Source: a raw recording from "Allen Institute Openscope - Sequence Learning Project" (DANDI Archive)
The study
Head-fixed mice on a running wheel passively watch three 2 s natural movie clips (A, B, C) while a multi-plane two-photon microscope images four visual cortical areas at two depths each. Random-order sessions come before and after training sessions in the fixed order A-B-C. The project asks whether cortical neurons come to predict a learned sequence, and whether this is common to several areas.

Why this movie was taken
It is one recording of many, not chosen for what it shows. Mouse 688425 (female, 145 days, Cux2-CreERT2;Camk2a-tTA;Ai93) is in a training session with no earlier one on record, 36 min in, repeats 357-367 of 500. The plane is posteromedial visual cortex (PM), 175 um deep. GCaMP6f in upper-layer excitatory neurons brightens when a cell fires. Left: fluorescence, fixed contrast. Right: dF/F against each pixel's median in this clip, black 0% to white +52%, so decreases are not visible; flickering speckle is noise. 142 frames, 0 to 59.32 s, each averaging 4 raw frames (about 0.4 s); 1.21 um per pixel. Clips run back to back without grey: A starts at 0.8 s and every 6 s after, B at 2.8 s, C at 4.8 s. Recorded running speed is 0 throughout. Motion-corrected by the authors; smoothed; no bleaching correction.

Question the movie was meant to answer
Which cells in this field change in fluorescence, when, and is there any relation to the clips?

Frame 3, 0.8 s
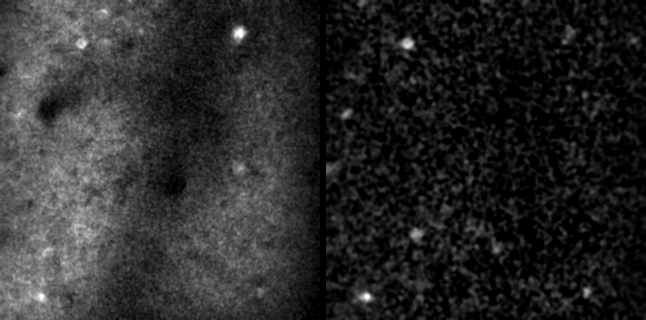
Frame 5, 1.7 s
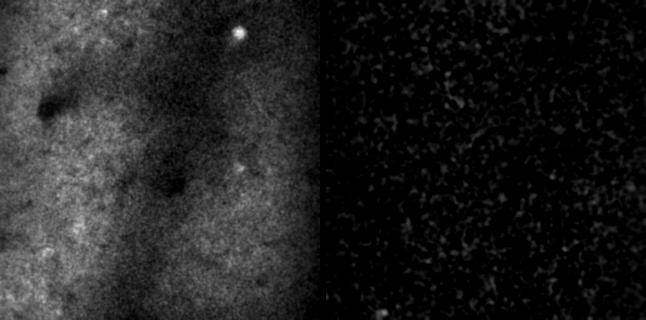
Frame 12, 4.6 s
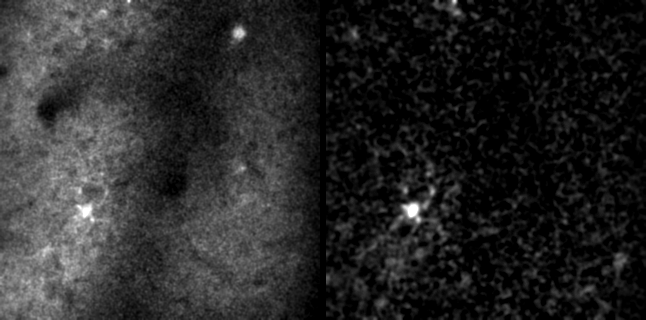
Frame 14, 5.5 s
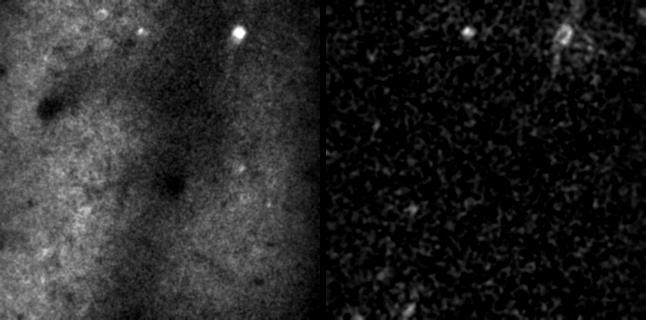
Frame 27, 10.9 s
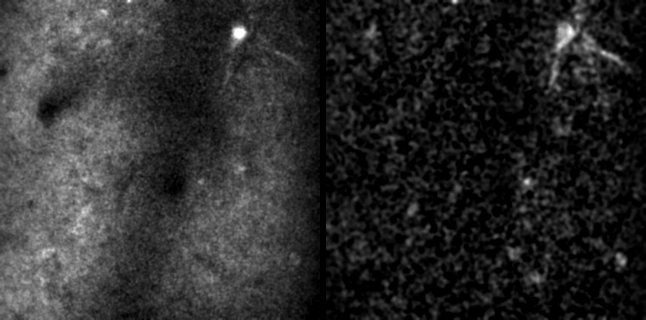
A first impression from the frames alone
Stimulus-locked cells appear to drop in and out in groups over tens of seconds. Seen in the frames and notes: three cells tuned to different clips share a gap. The upper-patch cell responds strongly at 0.8, 6.7, 42.9, 48.8 and 54.7 s, the late-B neuron at 4.6, 10.5, 34.5, 46.7 and 58.7 s, and the far-edge cell at 8.4, 38.7, 44.6 and 56.8 s. None gives a strong response from about 12 to 34 s. The B pair is weak at 3.8 and 9.7 s but strong at 16.0, 21.5-21.9 and 27.8 s, inside that gap, and the bright neuron's level is also highest then. The B pair's return at 51.3-51.7 s is an exception. Inference: the response subset may follow a slow network state while phase tuning stays fixed. The mouse was still throughout, so running does not explain it. The cells were noticed because they repeat, so the grouping could be selective.

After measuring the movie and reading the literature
Visual neurons fade for several movie repeats
While a still mouse watched the same three clips over and over, eight of 21 clip-locked cortical units gave no clear response for three repeats while four others responded on all of them, but one minute with ten repeats cannot show whether a shared slow state did this or what caused it.

Upper-layer neurons in PM fire brief, precisely timed bursts to a repeated clip, but not on every repeat. The first reader saw three cells, tuned to different moments, weak from about 12 to 34 s while a pair tuned to clip B was strong. The traces confirm the times; small responses remain in the gap, so "weak" is better than "silent".

What is missing comes first. There are no eye, pupil or axial data, no other planes and only 10 of 500 repeats. The cause is untested and the gap is one event.

In an unselected set of 21 clip-locked units, chosen by a loose rule that random times often pass, 8 have no clear response in repeats 3-5 and 4 respond on all three. That exceeds shuffles, even allowing any three-repeat window (p=0.007 permuted, 0.022 circular). Twenty triples share such a gap against 3-4 expected (p about 0.013), correcting my earlier misreading. But these counts include the cells picked for this pattern. Without the six named units, 5 of 15 are silent (p=0.03-0.04 for this window, 0.25-0.27 for the best one), and no shared component remains (p=0.53).

A component of both signs is present with named cells: p=0.011/0.028 for all, 0.0025/0.0055 in 15 stronger units. It is fragile: 0.065/0.11 with local baseline, 0.10/0.15 with neighbours dropped. The far-edge cell does not covary with the other two. Another mouse's PM shows it with loose cells but not strict ones; V1 of this mouse does not.

Firmer is persistence: adjacent repeats have similar amplitude (p=0.001, positive in 13 of 21 units), lost by two repeats. The timescale is about 6-12 s.

Imaging faults are unlikely: shifts are about 0.1 px and template match is constant; the named cells' quiet contrast is unchanged. Against this, the component correlates with a tiny x shift and one other spot changes quiet contrast. Excerpting matters more: one minute cannot separate a recurring state from one coincidence.

The best reading is known gain variability of fixed-time episodes, as described in V1 (PMC8397750), with a possible weak shared part. Same-moment cells with opposite amplitude (r -0.79, -0.72) would fit gaze as well as a network state. Pupil-linked changes in movie responses are also known (PMC9481246). What is left as new is PM and the one-minute scale, in one clip. No source paper was found. The decisive test is all 500 repeats with eye tracking and the other planes.

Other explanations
For the grouping:
1. Chance overlap of independently wandering cells, sharpened by choosing the cells: about 40%. For: held-out failures; at least one qualifying triple occurs in 75% of permuted and 93% of circular shuffles. Against: 20 triples and 8 of 21 exceed both nulls.
2. Gaze, pupil or small movements: about 35%. For: cells tuned to the same instant swap, (21,294) vs (308,40) r -0.79 and vs (82,43) r -0.72. No eye data; untested. Running is recorded as 0.
3. Internal network state independent of gaze: about 15%. For: 15 never-named units relate to the three-cell axis, mean r2 0.187 vs 0.111, p=0.027. Nothing here separates it from 2.
4. Axial or residual motion: about 7%. Against: template match 0.838/0.836/0.837, unresponsive cell 1799-1857; quiet contrast of the five named small cells alike inside and outside the gap (within 1.5 SE). For: the component follows residual x shift (rho -0.70, p=0.025, one of four tests), though it is under 0.1 px; one other spot, (187,250), differs in quiet contrast by about 2.2 SE.
5. Slow baseline or bleaching: about 3%. Local baseline keeps lag-1 (p=0.001) but weakens the component.
6. Saturation: only at peaks of a few spots and the bright soma; cannot make gaps.

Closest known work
Nearest: PMC8397750 (opened; Xia et al. 2021). Mouse V1 movie responses are precisely timed episodes with unstable gain; tensor components have trial factors. Same: fixed timing, variable gain, groups with their own trial factor. Left as new: only PM, 6 s repeats within one minute, and adjacent-repeat persistence, in one clip.
PMC9481246 (opened): similarity of movie responses across repeats follows pupil and behaviour. Differs: Neuropixels, 30 s movie; no opposing-group test in passages read.
PMC11093384 (opened): dLGN firing coupled to pupil from seconds to minutes, also during movies and without locomotion or saccades. Differs: thalamus; opposition is between tonic spikes and bursts.
PMC4534383 (opened): shared multiplicative and additive variability, cat visual cortex.
PMC10956720 (opened): spatially correlated single-trial deviations in mouse V1; no slow persistence in passages read.
PMC9186107 (opened): arousal-linked slow drift, macaque V4, 30 min windows.
PMC8397766 (not opened; abstract): movie-specific drift over weeks.

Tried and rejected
Lateral motion, template and brightness drift; quiet contrast; saturation; inverted-image control, 0 false peaks in five movies. Local baseline, leave-one-out, stricter cells and held-out cells: results for and against given above. Global change in responder number: none found (p=0.24).
Circular shifts preserve each cell's own persistence, so only the permuted p is used for lag-1. Many tests were run; p values are uncorrected.
Excerpting and processing: only 10 of 500 repeats, so the gap is a single event. Traces come from the 8-bit fluorescence panel, not the dF/F panel, so black clipping cannot hide responses. Averaging four raw frames (0.4 s) can change peak height but not remove responses for several repeats.
Checks and part of 14 failed with code errors and were rerun.

